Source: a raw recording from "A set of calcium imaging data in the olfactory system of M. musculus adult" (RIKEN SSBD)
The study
In vivo two-photon GCaMP imaging of sensory neurons, their axon terminals in glomeruli, and mitral/tufted cells, comparing nasal airflow (natural breathing, artificial sniffing or continuous flow) and odors at several dilutions.

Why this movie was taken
One trial of a series with guaiacol or acetophenone under periodic or continuous airflow. Here the label is read as acetophenone 1:100 with periodic airflow, one artificial sniff per 0.6 s. Another trial has the same caption. The signal is inferred to come from mitral/tufted cell dendrites in glomeruli; GCaMP variant not recorded. Both panels show the same 509 x 24 µm strip. Top: fluorescence (gray). Bottom: dF/F against the mean of 47-52 s, blurred by 4 µm: black no change, red +30%, yellow +80%, white +150% or more, blue -25%, cyan -50%. 207 frames, 0.106 s apart (each the mean of 3 scans, about 6 frames per sniff), cover 47.0-68.8 s of a 76 s recording. Odor time is not recorded; onset near 54 s is inferred from signals in sampled trials of the series. Detector offset is not subtracted; motion and bleaching are uncorrected. The recording was not chosen for what it shows and may be uneventful.

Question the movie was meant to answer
Does fluorescence along the strip change with the sniff rhythm or around the inferred odor time, and where and in which direction?

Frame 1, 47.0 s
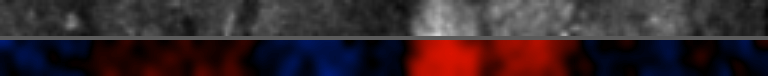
Mitral and tufted cells, the bulb's output neurons, each send an apical dendrite into a single glomerulus, where axons of sensory neurons sharing one odorant receptor release glutamate onto the tuft. Periglomerular and short-axon cells shape that drive by inhibition. GCaMP reports calcium entering the tufts, a slow proxy for their synaptic input and spiking. In awake mice, sensory axons respond to airflow in about half of glomeruli (PMC13116878), so sniffing alone can pace glomeruli before any odor arrives. Here artificial sniffs come every 0.6 s, and acetophenone, inferred to arrive near 54 s, will test whether odor adds to, reshapes or suppresses that rhythm.

Before the inferred odor time, activity is already uneven. Two neighbouring domains, each about 50–60 µm wide and probably separate glomeruli or parts of one, hold the brightest GCaMP and stand roughly 25% and 17% above their own 47–52 s average, with a dimmer gap between them. A broader stretch on one side is slightly raised, and the tissue between it and the bright pair is slightly below average. This patchwork fits tufts caught at a high point of sniff-driven calcium, but spontaneous bursting or tissue motion could look the same. One frame cannot show rhythm; repetition every six frames would.

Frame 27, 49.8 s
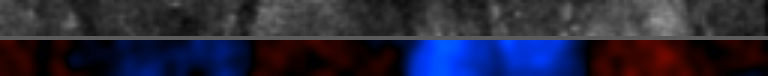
The sniff rhythm is probably pacing these glomeruli before the inferred odor arrival. GCaMP in the stronger domain of the bright pair swings repeatedly between about 25–30% above its average and 25% below, and its partner swings about two-thirds as far, with high points at 47.0, 48.8 and 49.3 s and troughs at 48.0 and 49.8 s. Placed on the 0.6 s sniff cycle, these moments fall in a consistent order, high, falling, low and rising again. Spontaneous bursting, raised earlier, is now less likely. The likely drive is airflow-sensitive receptor axons releasing glutamate onto the tufts each sniff, with calcium cleared between sniffs.

The stretches flanking the pair swing weakly, by about 5%, and roughly opposite to it, rising as it dims, while a farther stretch peaks slightly later than the pair. Such phase differences could come from differently timed sensory input or from periglomerular inhibition. The domains dim as wholes within fixed borders, so sideways motion cannot easily explain the large swing, though focus shifts could contribute to the weak ones.

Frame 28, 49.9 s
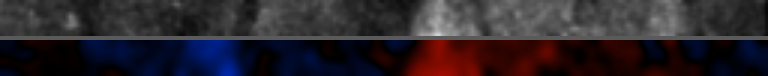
Calcium surges back into the paired tufts, probably as the next sniff drives airflow-sensitive receptor axons to release glutamate together. Within one frame (0.1 s), GCaMP climbs from about 25% below average to above it in the stronger domain, and from about 20% below in its partner. The rise comes one 0.6 s sniff after the 49.3 s high point, which supports sniff pacing over random bursting.

The two domains do not recover equally: one reaches roughly 14% above average, while its partner is only about 7% above. Stronger or earlier input to the first is one explanation, and it would fit two separate glomeruli; a difference in local inhibition is another.

The stretch beyond the weaker domain loses most of its slight elevation, while the farther tissue on the other side of the pair stays below average, again roughly opposite to the pair. A brightness change shared by the whole field is therefore unlikely, although a sniff-locked focus shift could still contribute.

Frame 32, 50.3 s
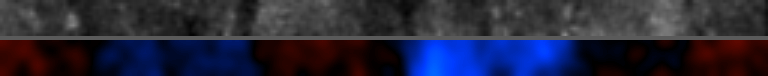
The paired tufts complete one sniff-paced calcium cycle. GCaMP in both peaks in the same frame at 50.0 s, about 30% above average in the stronger domain and 17% in its partner, then falls in about 0.3 s to roughly 24% and 18% below. Their shared peak frame favours stronger input, rather than clearly earlier input, to the first domain. Glutamate release from airflow-sensitive axons probably wanes between sniffs while pumps and exchangers clear calcium; inhibition could hasten the fall. So quick a drop needs a fast GCaMP or some help from tissue movement.

The farther tissue, which I described as roughly opposite to the pair, is better read as lagging: it rises to about 5–8% above average at 50.1 s, then dips by 50.3 s. Delayed sensory drive could explain this, but thin processes there also sharpen briefly, so a focus shift remains possible. The stretch between it and the pair brightens weakly only as the pair dims, closer to true opposition.

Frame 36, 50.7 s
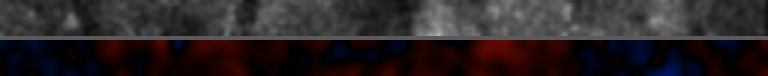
The paired tufts go through another sniff-paced calcium cycle, still before the inferred odor time. GCaMP lifts from its trough at 50.4 s, then jumps within one frame to about 27% above average in the stronger domain and 15% in its partner. This plateau at 50.5–50.6 s follows the 50.0 s peak by about one sniff, as expected if airflow-sensitive axons release glutamate together each sniff. By 50.7 s the stronger domain is almost back to average while its partner stays slightly raised, so input or inhibition may end at slightly different times in the two, which would suit separate glomeruli.

The stretch beyond the weaker partner peaks at 50.4 s, a frame ahead of the pair, so I would now call it phase-leading, not opposite. The farther tissue on the other side turns positive only at 50.7 s, again lagging by about 0.1–0.2 s. Staggered sensory drive probably explains this order, but the very fast fall and weak flanking swings leave room for sniff-locked focus shifts.

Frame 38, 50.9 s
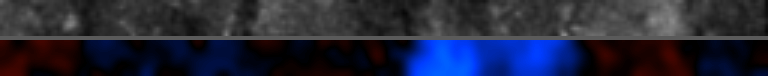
The paired tufts enter the off phase of another sniff cycle, with odor still not expected. GCaMP drops in both domains to roughly 16% below average in the stronger one and 10% in its partner at 50.8 s, then to about 27% and 19% below at 50.9 s. Low points near 49.8, 50.3–50.4 and now 50.9 s lie about one sniff apart, strengthening the case for airflow pacing. Axonal glutamate release has probably lapsed while calcium is pumped out. The partner, still slightly raised at 50.7 s, nearly catches up, so any delay in its decline is less than a frame.

The stretch beyond the partner turns slightly positive as the pair falls, consistent with its early phase, while the farther tissue on the other side slips below average about 0.2 s after the pair began falling. Small bright structures outside and at the partner's edge remain visible as the pair's diffuse neuropil dims, making a large focus shift less likely, though not a small one.

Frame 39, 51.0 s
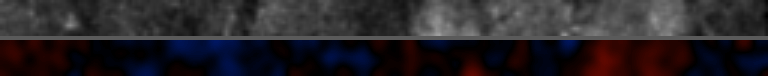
The paired tufts start another sniff-driven calcium rise, still before the inferred odor time. GCaMP in both climbs within one frame from about 27% and 19% below average to average, a fluorescence gain of roughly 40% in the stronger domain and a quarter in its partner. Airflow-sensitive axons have probably begun a new synchronous glutamate release. The surge comes about 0.53 s after the one at 50.5 s. Frames do not divide evenly into a 0.6 s sniff, so this one probably samples the rise earlier, and its lower level need not mean weaker input.

The two domains recover together across their width, which favours shared timing over a clear lag between them. The stretch beyond the partner is already about 7% above average, supporting its earlier phase, while the farther tissue on the other side stays slightly below, consistent with lagging. A sniff-locked focus shift could still contribute, particularly to these weaker flanking swings.

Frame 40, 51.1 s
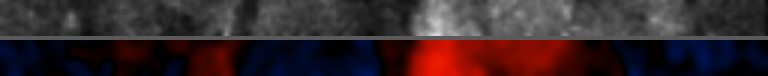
The paired tufts carry the new sniff-driven calcium rise to a high level, still before the inferred odor time. In one frame GCaMP goes from near average to about 25% above it in the stronger domain and 16% in its partner, 1.1 s, or about two sniffs, after the 50.0 s peak. The stronger domain leads in amplitude again, as expected if airflow-sensitive axons deliver more glutamate there or local inhibition is weaker; timing alone would explain it less well, since both left the trough together.

The stretch beyond the partner falls from about 7% above average to about average, again ending early. Part of the farther tissue on the other side turns positive by a similar amount, about a frame after the pair began its surge, so its lag looks shorter this cycle. A thin process brightens there at the same moment; its own calcium could be rising with the tissue around it, or a sniff-locked focus shift could explain some of that rise.

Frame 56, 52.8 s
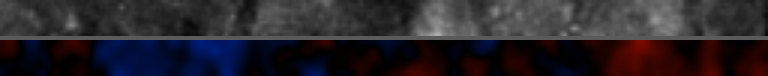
The paired tufts keep cycling with the sniffs, still before the inferred odor time, and their mid-level calcium now is probably a phase of that cycle rather than a loss of rhythm. GCaMP in the stronger domain swings from about 25% above average to 22–25% below at 51.4–51.6 s, then to 15–28% above at 51.7–51.8 s, 10% below at 52.0 s and 23% above at 52.3 s, with its partner following at about two-thirds the amplitude.

Both domains are near average at 52.5 s, the partner slightly higher, and again at 52.8 s. These moments fall three sniffs after 50.7 and 51.0 s, when the pair was likewise falling and then rising through average. The flanks repeat too: at 52.8 s, the stretch beyond the partner is raised and the farther tissue is below average, as at 51.0 s. Airflow-sensitive axons probably pace this whole sequence, though repeated sniff-locked focus shifts could also contribute.

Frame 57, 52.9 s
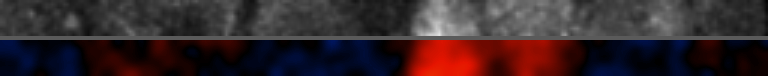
The paired tufts launch another sniff-driven calcium rise, still before the inferred odor time, which bears out the reading that they were in the rising phase at 52.8 s. Within one frame, GCaMP climbs from near average to about 27% above it in the stronger domain and 15% in its partner. This closely repeats the 51.0–51.1 s step three sniffs earlier, as expected if airflow-sensitive axons release glutamate in synchrony at a fixed point of each sniff.

The flanks replay their parts too. The stretch beyond the partner drops from about 7% above average to slightly below, ending early, while the farther tissue turns from below average to slightly above. A thin process there brightens with that tissue, as at 51.1 s, but structures around it shift sideways by only about 0.2 µm with the sniffs, so sniff-paced calcium in the process itself is the simpler reading; a small shift in depth cannot be excluded. With a rhythm this regular, any odor effect should be judged against the same sniff phase.

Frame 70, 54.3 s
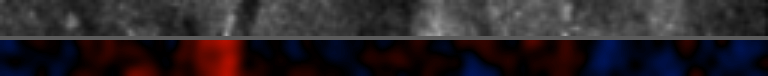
The paired tufts keep following the sniffs up to the inferred odor time, with no clear odor response yet. GCaMP falls to about 23% below average in the stronger domain and 17% in its partner at 53.3–53.4 s and again at 53.9 s, one sniff apart. Between the troughs it recovers together to about 26% and 17% above average at 53.6 s. The 54.1 s high point, about 21%, is slightly weaker than those at matching phases, 51.1 and 52.3 s, but one small difference is no evidence of suppression. The near-average state at 54.3 s is the falling phase seen three sniffs earlier at 52.5 s.

The farther tissue stands out slightly more: a patch at its edge reaches roughly 20% above average at 54.3 s. It reached 12–13% at 51.2 and 53.6 s, and its lag predicts a rise now, so this is a somewhat larger version of an existing sniff swing. Early odor-driven glutamate release could have added to it, as could a small focus shift, since the adjoining thin process brightens too. Repetition or growth over the next sniffs would help decide.

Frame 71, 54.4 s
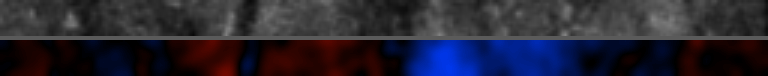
The paired tufts drop into the off phase of the sniff cycle, so the rhythm continues just past the inferred odor time with no clear odor response. Within one frame GCaMP falls from near average to roughly 18% below in the stronger domain and 13% in its partner, about one sniff after the 53.9 s trough and almost as deep. Airflow-driven glutamate release has probably lapsed while calcium is cleared. Because this drop was due at this phase, it is no evidence of odor-driven suppression.

The farther patch that stood out at 54.3 s already falls to roughly 7% above average as its thin process fades. So brief a rise fits lagging sniff input better than sustained odor drive, although a single sniff-locked odor burst remains possible. The tissue between it and the pair turns weakly positive, again opposing the pair, and the stretch beyond the partner begins to recover, consistent with its early phase.

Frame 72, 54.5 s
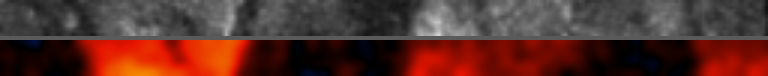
Tufts at two sites probably give their first clear odor response about 0.5 s after the inferred odor onset. In the farther tissue, a zone roughly 110 µm wide switches on within one frame: GCaMP climbs from near average to about 40% above it across two adjoining lobes, perhaps one large glomerulus or two neighbours. In the same frame the opposite end of the strip, beyond the pair, rises to nearly 20% above average, more than it has swung so far. Until now the farther tissue swung weakly and lagged the pair; at 49.9 s, a similar rising phase, it was below average. Acetophenone probably recruits receptors whose axons release glutamate here on inhalation. The broad rise within sharp borders, with landmarks in place, is hard to explain by movement. The patch at 54.3–54.4 s lies inside this zone and could have been an early odor effect or its usual sniff swing.

The paired tufts surge on schedule to about 21% and 15% above average, within their pre-odor range, so the new drive looks selective. Tissue between the two active regions settles near average. Recurrence over coming sniffs would strengthen the odor reading.

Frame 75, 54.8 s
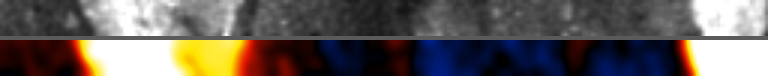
Acetophenone now probably drives strong glutamate release onto at least two sets of tufts. Within one frame, at 54.6 s, GCaMP in the farther zone leaps to about 150% or more in the outer lobe and roughly 100% in the lobe nearer the pair. The opposite end of the strip, beyond the stronger domain's partner, jumps from about 20% to beyond the 150% limit. Raw fluorescence in the outer lobe and opposite end is higher still at 54.8 s, while the nearer lobe has already slipped to about 90%, all within fixed borders, so movement cannot account for them. The lobes' unequal response may reflect two glomeruli or uneven input within one.

The paired tufts instead peak at 54.6 s, at 33% and 20%, marginally above their pre-odor highs, then fall to roughly 8% and 5% below average by 54.8 s, as their sniff phase predicts. Odor drive is therefore selective, and does not yet clearly suppress the pair. Tissue between the partner and the newly active end dips weakly from 54.6 s; lateral inhibition is possible, but sniff phase could also explain it.

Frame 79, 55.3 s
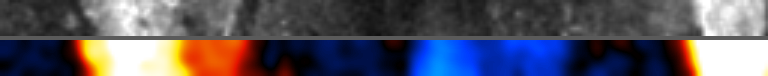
Acetophenone probably now suppresses the paired tufts, whose sniff-driven calcium rise fails for the first time. GCaMP should have surged by 55.1–55.3 s, judging by the 54.6 s peak and matching phases three sniffs earlier. Instead it sinks steadily from roughly 8% below average to 30% below in the stronger domain and 20% below in its partner. Lateral inhibition from neighbouring interneurons is one candidate; odor blocking the airflow-sensitive receptors would also remove the drive. A delayed or missed sniff remains possible until the next cycles.

The odor-driven tufts retain high calcium, but the farther zone's nearer lobe declines from about 90% to 43% above average without an upswing. The outer lobe and opposite end stay largely at or beyond the 150% limit, though raw signal dims in both, so glutamate drive is probably waning there too. Tissue between the farther zone and the pair dips by up to 9%, a little beyond its usual swing, and that beyond the partner stays near average, which argues against a field-wide loss.

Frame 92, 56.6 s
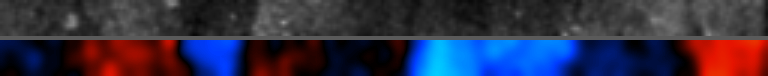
The odor-evoked burst collapses while the paired tufts stay suppressed, although airflow is still pacing their neighbours. GCaMP in the outer lobe and the opposite end falls from about the 150% limit to roughly 25–30% above average by 56.4 s. The outer lobe decays smoothly, as expected of calcium clearance with little new input; the opposite end pauses near 80% at 55.8–56.0 s and rises slightly at 56.6 s, about one sniff apart, so a little sniff-timed input probably remains there. Receptor adaptation could cause the loss.

The nearer lobe crosses average by 55.7 s and sinks to about 20% below, deeper than its weak pre-odor swings, suggesting inhibition, after-hyperpolarization or lost drive. This different course favours two glomeruli.

The paired tufts hold at about 40% and 30% below average through further expected sniffs. Tissue between the farther zone and the pair meanwhile peaks near 55.4, 56.1 and 56.7 s, swinging about twice as widely as before odor, and the stretch beyond the outer lobe pulses with it. I would therefore drop a missed sniff: the pair has lost its response, not the airflow. The weak tissue's peaks also come about 0.15 s earlier in the sniff than before, so odor has probably shifted the timing of its input.

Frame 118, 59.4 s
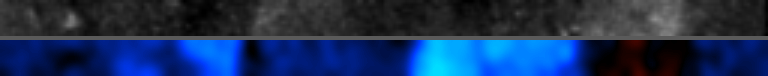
The odor-evoked burst ends while suppression persists, so lateral inhibition driven only by the burst glomeruli becomes a weaker explanation. GCaMP in the outer lobe passes average near 57 s and drifts to about 17% below by 59.4 s, while the opposite end returns to about average by 57.6 s and then slips a few percent below, with only small sniff-timed ripples. Strong glutamate drive has probably ceased and calcium has cleared.

The paired tufts stay almost flat, about 43% below average in the stronger domain and 35% in its partner. That is well below their pre-odor troughs of about 26% and 20%, so they have probably lost tonic as well as sniff-paced input. The nearer lobe remains about 25–30% below. Lasting odor block of airflow-sensitive receptors, or inhibition driven from glomeruli outside the strip, could explain this. In other mouse experiments, suppressed mitral/tufted calcium was nearly always accompanied by reduced glutamate signal (PMC8059884), which favours lost excitation.

Tissue between the farther zone and the pair follows every sniff, from about 12% below average to 9% above. A spot about 4 µm across within it more than doubles in brightness near 56.6, 57.2, 57.8, 58.4 and 59.0 s, just ahead of its surroundings. A fixed bright landmark nearby does not pulse this way, so the spot is probably a small neurite or cell with sniff-paced calcium rather than a sign of movement.

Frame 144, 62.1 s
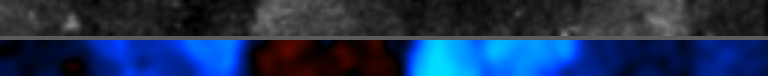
Weakly modulated tissue keeps following the sniffs while the paired tufts stay shut down, and its timing changes abruptly near 60.5 s. GCaMP between the farther zone and the pair peaks at 59.7 and 60.4 s, about 10% above average. The stretch beyond the partner then jumps to nearly 20% above at 60.6 s, about twice its earlier highs, with another rise at 61.2 s. Just after the jump, the between-tissue and the tissue beyond the outer lobe dip to 11–12% below at 60.8 s, and their next clear peaks come at 61.1–61.2 and 61.7 s, smaller and later in the sniff, close to their pre-odor phase. Acetophenone probably left the airflow at this point, about 6 s after the burst began, releasing these glomeruli from an odor effect on input timing. The jump could be an off response or brief disinhibition; a disturbance of flow as the odor switched is also possible.

The pair ignores the change and remains flat, about 44% and 36% below average. Its own input is probably still blocked or inhibited. The nearer lobe stays about 30% below, and the outer lobe sinks to roughly 19% below, so undershoot no longer separates the lobes as cleanly; lost tonic drive or bleaching could contribute.

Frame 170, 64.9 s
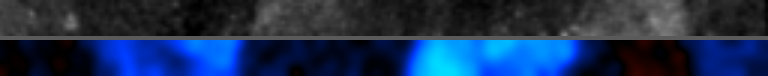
The paired tufts stay shut down while weaker tissue around them follows the sniffs at nearly its pre-odor timing, so airflow continues but no longer reaches this pair as calcium. GCaMP in the pair remains flat at about 44% and 36% below average, including at 62.6, 63.1 and 64.9 s. With the odor probably gone for some 4 s, continuing odor delivery is a poorer explanation than persistent receptor block, or inhibition long outlasting the burst; nothing here separates these two.

The tissue between the farther zone and the pair is raised by about 4–10% at 62.2, 63.5, 64.0 and 64.6 s, but slightly below average at 62.6, 63.1 and 64.9 s. Folded onto 0.6 s sniffs, these values sort by phase. The tissue beyond the outer lobe pulses more widely, reaching 13% at 64.7 s just after the between-tissue peaks. The stretch beyond the partner pulses more weakly and less regularly.

The nearer lobe stays about 30% and the outer lobe about 20% below average. Because the weaker regions still exceed their baseline, uniform bleaching cannot readily explain that deficit, so lost tonic input is more likely.

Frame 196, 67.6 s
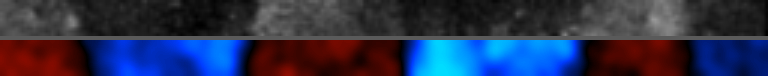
The paired tufts show no sign of recovering: 13 s after the inferred odor arrival, calcium remains about 44% below average in the stronger domain and 35% in its partner. Even at 66.7 s, when pre-odor phase predicts a surge, GCaMP stays flat. Lasting receptor block or sustained inhibition would still explain this. The nearer lobe remains about 30%, the outer lobe 20% and the opposite end 12% below, all without a clear sniff rhythm, so loss of drive probably extends to odor-excited tufts.

The tissue between the farther zone and the pair is raised by about 8–11% at 65.8, 66.3 and 67.6 s, weakly at 65.3 s, and near average at 66.7 and 67.2 s. These values again sort by sniff phase, supporting continued airflow. The stretch beyond the partner now peaks about 0.1 s earlier in the sniff than before odor, at 65.9 and 67.0–67.1 s, so its timing has not fully returned. It and the tissue beyond the outer lobe peak within about 0.1 s of the between-tissue, so closely timed input probably reaches all three. Their averages have crept about 5% above baseline, as slow recovery or drift would both do.

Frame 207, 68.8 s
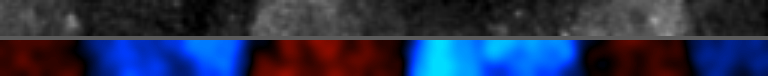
The airflow rhythm still reaches the weakly modulated tissue while the paired tufts stay shut down to the end, about 14–15 s after the inferred odor arrival. GCaMP between the farther zone and the pair is raised by about 10% at 67.6, 68.2 and 68.8 s and falls to about average at 67.9 and 68.5 s, so the 0.6 s sniff period shows directly. The tissue already rises at 68.1 s, while both flanking stretches are near average; they peak at 68.3 s, at about 15–17%, and stay slightly raised as it falls at 68.4 s. Simultaneous movement alone fits this lag poorly; staggered sensory input is likelier.

Through these two sniffs the pair stays flat, about 43% and 35% below average, and both lobes remain low. Acetophenone has therefore probably left lasting, glomerulus-specific loss of drive, through receptor block or inhibition. No recovery is visible. Slow drift may add to the gradual rise of the weak tissue, but it cannot explain a rhythm that vanished within one sniff and a level that fell mostly within about a second and then held.

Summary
Sensory axons excite mitral/tufted tufts within glomeruli, local interneurons shape that drive, and GCaMP reports the resulting tuft calcium. From 47.0 to about 54.6 s, two paired domains cycled with the 0.6 s sniffs, the stronger by about 26% either side of its average and its partner by 18%, probably driven by airflow-sensitive axons. Neighbouring tissue swung by 4–7% at other phases. At 54.5–54.6 s, soon after the inferred odor onset, a farther two-lobed zone and the opposite end switched on together, and the outer lobe and opposite end reached the 150% limit. Acetophenone probably drove this burst, which had largely faded by 56.4 s and ended by about 57.6 s. The pair peaked once more at 54.6 s, then missed its surge at 55.1–55.3 s and stayed flat, about 43% and 35% below average, to 68.8 s. Both lobes also ended below baseline. Weakly modulated tissue kept the sniff period throughout, so airflow continued. From about 55 to 60.5 s its peaks came roughly 0.15 s earlier in the sniff, and the between-tissue swung over twice as widely. Near 60.5 s the stretch beyond the partner jumped by nearly 20% and timing moved back toward its pre-odor phase, probably as odor left. Receptor block or lasting inhibition could explain the pair's silence.

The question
Largely answered. Fluorescence follows the sniff rhythm: the paired domains rise and fall once per 0.6 s before odor, and neighbouring tissue keeps that period to the end. In a trial with guaiacol and continuous airflow these pre-odor swings are absent, so they need sniff pulses. Fluorescence also changes around the inferred odor time, in both directions: up in the two-lobed zone and opposite end (54.5–54.8 s), down with loss of rhythm in the pair (missed surge at 55.1–55.3 s). The nearer lobe first rises, then falls below average (55.7 s onward), and the outer lobe follows near 57 s. The second acetophenone trial repeats all this. In periodic-airflow guaiacol trials the same pair is instead excited and resumes its sniff rhythm soon after the response ends, so the pair can respond and its silence is odor-specific. Cause remains open: odor timing is inferred and there is no odor-free trial. Slow drift may affect late baselines, but not the burst or the abrupt loss of rhythm.

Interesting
1. The pair's suppression outlasts the neighbouring burst by over 10 s, and the probable odor period by about 8 s, and sits far below its pre-odor troughs (43% against 26% below average in the stronger domain). Tonic input is probably lost as well as sniff input. The persistence is clear, its mechanism unknown. Other work found that mitral/tufted suppression usually accompanies reduced glutamate (PMC8059884). Imaging sensory axons here would separate receptor block from postsynaptic inhibition; GABA-receptor antagonists and longer recordings would help.

2. During the probable odor period, weakly modulated tissue peaks about 0.15 s earlier in each sniff, then returns at least most of the way. A 4 µm spot in the between-tissue pulses strongly only in that period. The phase shift repeats in the second acetophenone trial but not with guaiacol. Acetophenone may retime weak sensory input without much changing its mean. Confidence in the shift is high, in its cause low. Recorded airflow and odor valves, with imaging of axons, would test it.

3. The two lobes respond unequally: the nearer peaks lower and undershoots by 55.7 s, while the outer sinks later. With guaiacol the outer lobe responds strongly and then falls silent for several seconds, while the nearer responds weakly and keeps its rhythm. They are probably two glomeruli. Wider-field anatomy and a dilution series could confirm it.

